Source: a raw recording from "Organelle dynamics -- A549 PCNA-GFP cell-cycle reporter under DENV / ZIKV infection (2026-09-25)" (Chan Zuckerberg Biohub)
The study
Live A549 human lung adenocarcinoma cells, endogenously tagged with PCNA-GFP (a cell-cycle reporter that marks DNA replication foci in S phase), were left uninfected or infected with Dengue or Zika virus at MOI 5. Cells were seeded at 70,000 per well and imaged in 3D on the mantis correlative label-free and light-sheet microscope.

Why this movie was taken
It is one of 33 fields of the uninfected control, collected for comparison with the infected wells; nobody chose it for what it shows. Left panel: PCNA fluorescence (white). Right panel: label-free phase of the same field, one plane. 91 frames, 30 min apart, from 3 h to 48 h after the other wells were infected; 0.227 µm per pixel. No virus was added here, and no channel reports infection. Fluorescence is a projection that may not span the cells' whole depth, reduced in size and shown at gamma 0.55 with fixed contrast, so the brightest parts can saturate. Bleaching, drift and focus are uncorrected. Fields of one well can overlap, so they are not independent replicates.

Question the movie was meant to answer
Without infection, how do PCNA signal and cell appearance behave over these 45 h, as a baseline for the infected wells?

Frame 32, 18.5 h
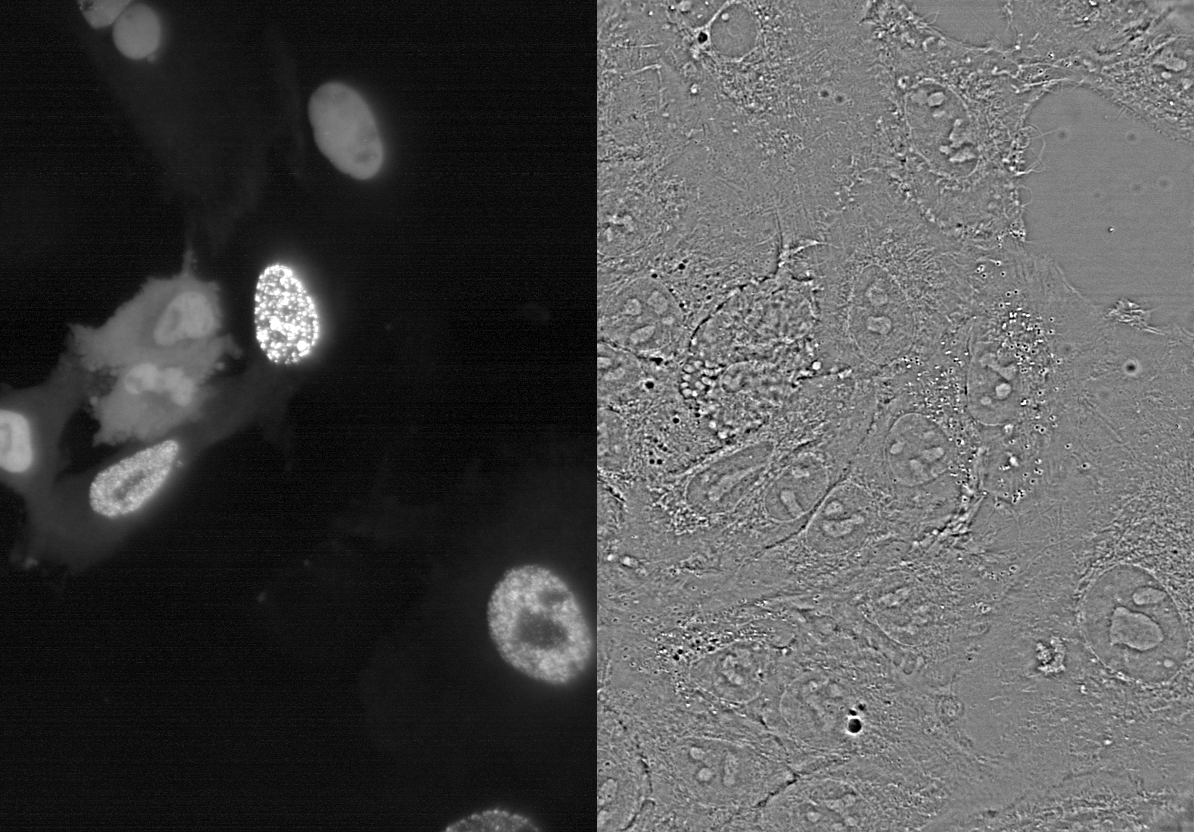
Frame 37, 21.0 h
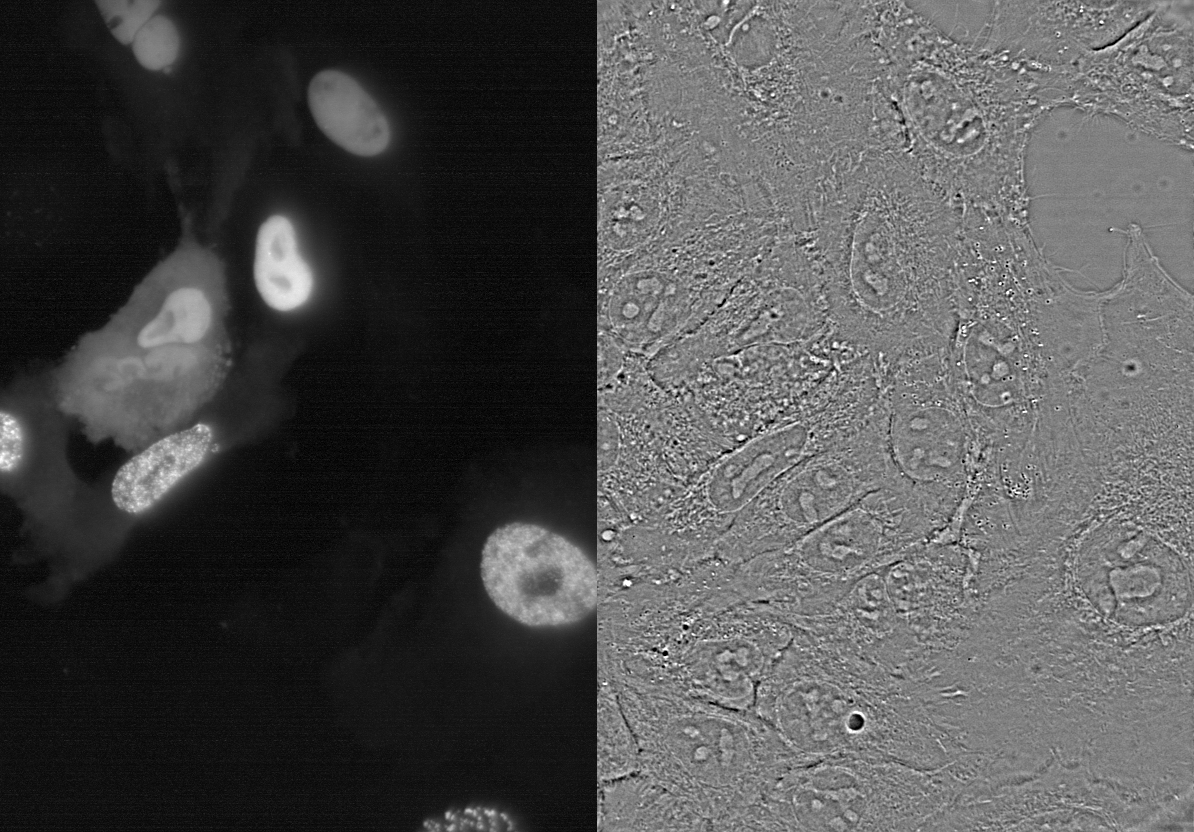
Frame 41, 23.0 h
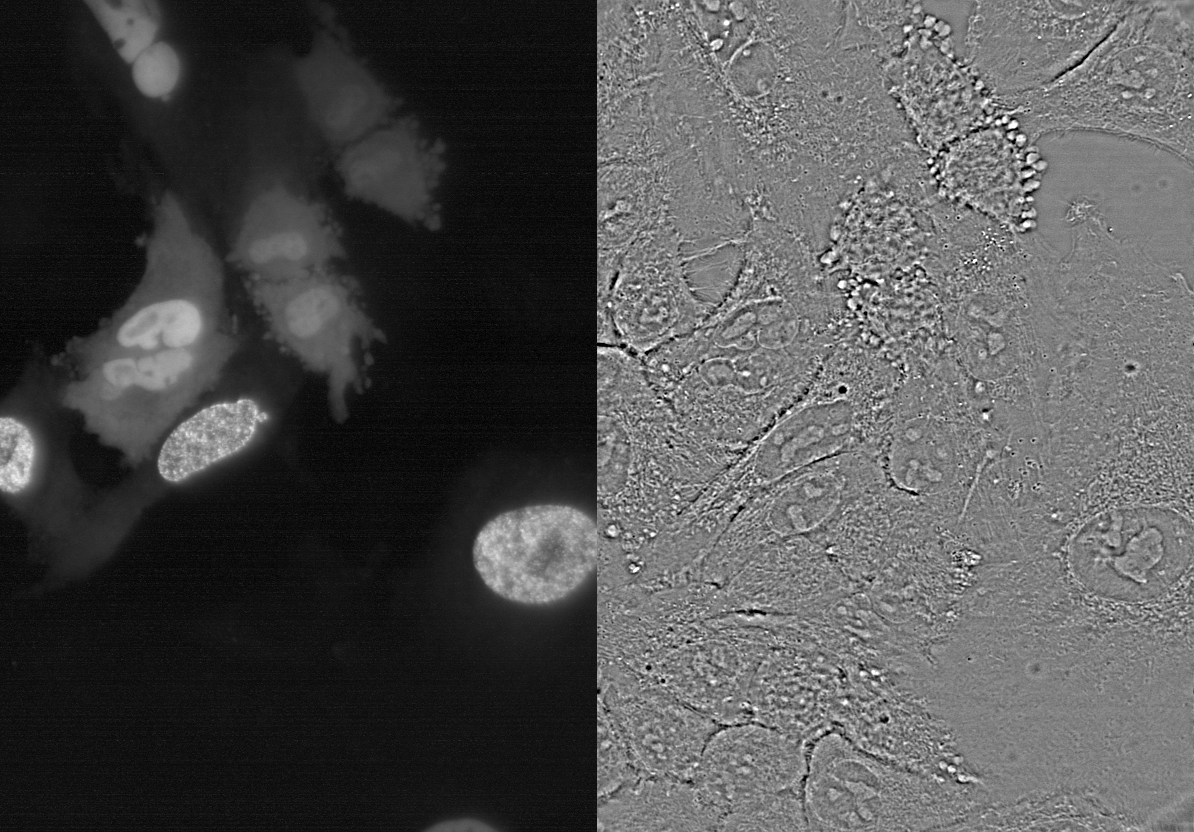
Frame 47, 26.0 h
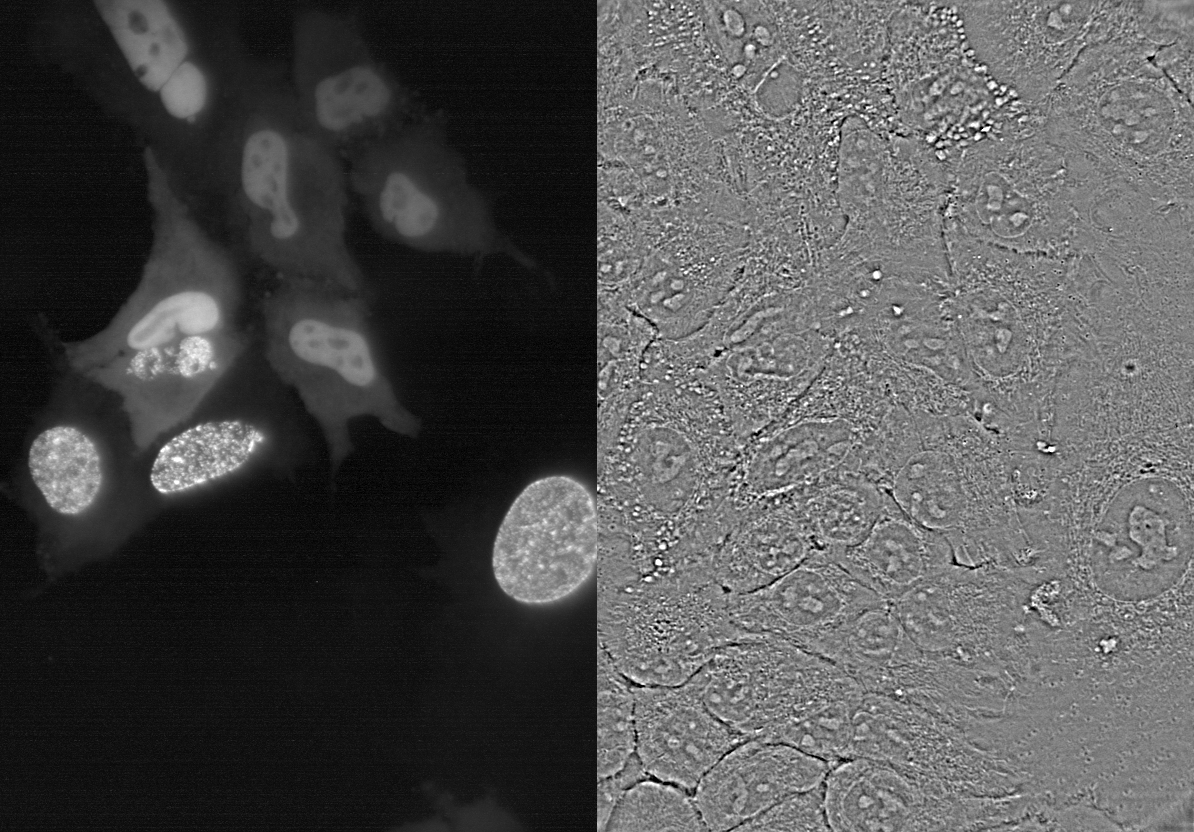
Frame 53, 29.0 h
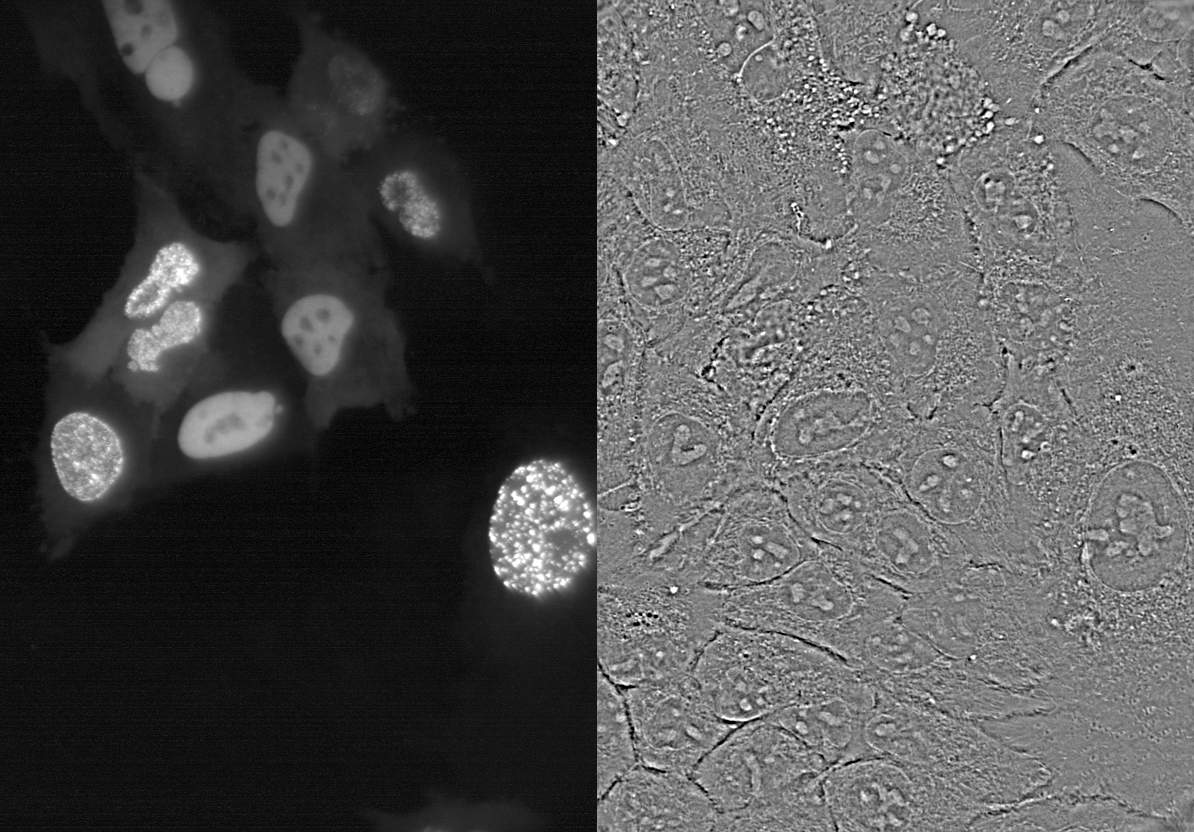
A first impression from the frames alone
In two lobed nuclei, loss of nuclear PCNA contrast comes just before replication foci appear. Frames: the lobed nucleus fades at 21.0 h, recovers by 22.0-23.5 h, fades again at 24.5 h and shows foci from 25.0 h. The irregular nucleus fades at 28.0-28.5 h, is speckled at 29.0 h and strongly focal by 30.0 h. Neighbouring nuclei stay sharp, so focus is an unlikely cause. Knowledge: envelope rupture releases soluble nuclear proteins, while chromatin-bound clamps can stay. Inference: the leak may only unmask foci by removing the soluble pool, like a natural pre-extraction. Alternatively, the change at G1/S could favour rupture, or entry of cytoplasmic factors could help trigger S phase. Against triggering, the first rupture at 21.0 h was not followed by foci, and the irregular nucleus did not start before its probable sister.

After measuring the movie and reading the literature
Leaky misshapen nuclei still show replication spots
In 2 of 2 misshapen uninfected cancer-cell nuclei seen to spill a replication protein into the cytoplasm, spots typical of DNA copying appeared within about two hours and while the spill was not yet reversed, so the leak did not prevent the apparent start of replication; whether the two are linked is unknown.

Not testable here: whether the membrane tore (no NLS, BAF or cGAS reporter), and whether foci are DNA synthesis (no EdU).

The fading itself is real, in 2 nuclei and 3 episodes. The lobed nucleus fell from nucleus/cytoplasm 2.7 to 1.8 at 21.0 h, recovered, and fell from 3.65 to 2.4 and 2.0 at 24.5-25.0 h, with a brighter cytoplasm. The irregular nucleus fell to about 1 at 28.0 h by two methods. Touching or nearby nuclei did not fade. The projection may miss part of the cell depth, and movement of a thin lobe could change brightness, but not easily raise the cytoplasm beside a steady sister. Compression, gamma and fixed contrast were allowed for; frames are not averaged in time. Rupture in misshapen G1 nuclei is the likeliest reading.

Simple unmasking is mostly ruled out. The irregular nucleus spent 28.0-28.5 h leaky with its smoothest texture. Spots of 25.0 h strength would have been detected in the intact lobed nucleus at 24.0 h, and grew 2.5-fold by 25.5 h. The faintest first puncta would not have been detected, so up to half an hour of unmasking is possible.

A causal link is not supported. One of 3 episodes was followed by 3.5 h without foci. The leaking nucleus led its sister in one pair and lagged in the other. None of 5 intact S entries examined in unsaturated strips faded, two of them lobed, and about 14 by eye showed no leak. No leak was found in 4 other control fields, all from the same well. Chance proximity for both nuclei is about 10% before post-hoc selection. With 2 nuclei, a raised risk of rupture near S entry can be neither shown nor excluded.

What remains is modest: in 2 of 2 leaking nuclei the leak did not prevent foci, and the first foci lay on a depressed background, unlike intact nuclei. How long the nucleus stayed open is unresolved, since two measurements disagree. Both cells of the lower pair later rounded up for mitosis.

The record has no paper. Nearest opened is PMC4962089, transient ruptures with comparable recovery but no cell-cycle timing found. In micronuclei, rupture in S/G2 is reported to end replication (PMC8605325). I found none timing PCNA foci against rupture of a primary nucleus, but searched only open titles and abstracts. NLS and BAF reporters with EdU at minute intervals would decide.

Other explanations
1. Leak only UNMASKS existing foci (first reader's inference), about 10% as main cause. Against: 1 of 1 nucleus that stayed leaky for two or more frames before foci (upper, 28.0-28.5 h) showed its smoothest texture then. In the lower nucleus, 25.0 h spots added digitally to the 24.0 h image were detectable (p99 16.8 to 40.7), then grew 2.5-fold by 25.5 h. In its favour: the faintest puncta would have been hidden (24.5 h lower, p99 16.8 to 17.6; 29.0 h upper, 5.9 to 6.4), so unmasking by up to about 30 min remains possible. Also in intact nuclei foci are readily visible at onset without any leak (5 of 5).
2. Leak TRIGGERS S phase, about 5%. For: lobed nucleus 2.5-3 h ahead of its sister. Against: first leak without foci, irregular nucleus 1-1.5 h behind its sister, S entries without leak.
3. Approach to S phase FAVOURS rupture in deformed nuclei, about 20%. Not excluded; two late-G1 episodes of three. Against as a general rule: 0 of 5 checked entries, including two lobed nuclei.
4. Repair foci rather than replication, about 5%. Against: nucleus-wide, hours long, then diffuse, and both cells of the lower pair round up at about 43 and 45 h (which nucleus is which is not certain after they overlap).
5. Focus, drift, bleaching, projection, under 5%: see observation; a touching nucleus stays bright while cytoplasm rises.
6. PCNA export or degradation without a tear, about 8%: needs an NLS marker.

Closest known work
Nearest opened: PMC4962089 (matched passages): spontaneous transient nuclear ruptures by NLS reporter, more in deforming nuclei, recovery half-times 13 or 67 min. Same: leak and recovery in deformed nuclei, repeated here in one. Differs: lamin A/C-deficient fibroblasts; searching its text for cell cycle, S-phase, G1, PCNA found nothing.
PMC8605325 (opened): micronuclei rupture in G1 or after replication begins; rupture in S/G2 prematurely terminates replication. Differs: micronuclei; here foci appear after the leak in primary nuclei.
PMC8080619 (opened): review citing Okamoto 2012, whose title says replication occurs in all lamina-positive and never in lamina-negative micronuclei (not opened).
PMC10329659 (opened): FUCCI; G1 more resistant to mechanical envelope stress than S or G2; fixed cells, gammaH2A.X.
PMC8035210 (opened): PCNA foci in some misshapen nuclei, none in multinucleated cells; no rupture timing.
PMC3342953: not in the open collection.
Left as new: only the timing, PCNA foci appearing during an unreversed leak of a primary nucleus, in 2 nuclei.

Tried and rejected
Automatic tracking with N/C-drop flags in five movies: too many false flags, lost faded nuclei; no rate drawn.
Segmentation of the lower nucleus is invalid: the sister contaminates ring and mask (at 24.5 h it picked the sister). Other5 frames 61-62 also failed (mask a third of the nucleus).
Whole-cell conservation not established: upper window 501k at 27.0 h, 469k, 461k, 463k, 426k at 29.0 h, then up to 674k at 31.5 h; possible neighbour signal.
Upper N/C in a check depended on ROI placement (already 1.5-1.7 at 26.0-27.0 h); checks used instead.
Withdrawn from my first draft: that interfocal signal stayed at cytoplasmic level for about an hour (a check disagrees).

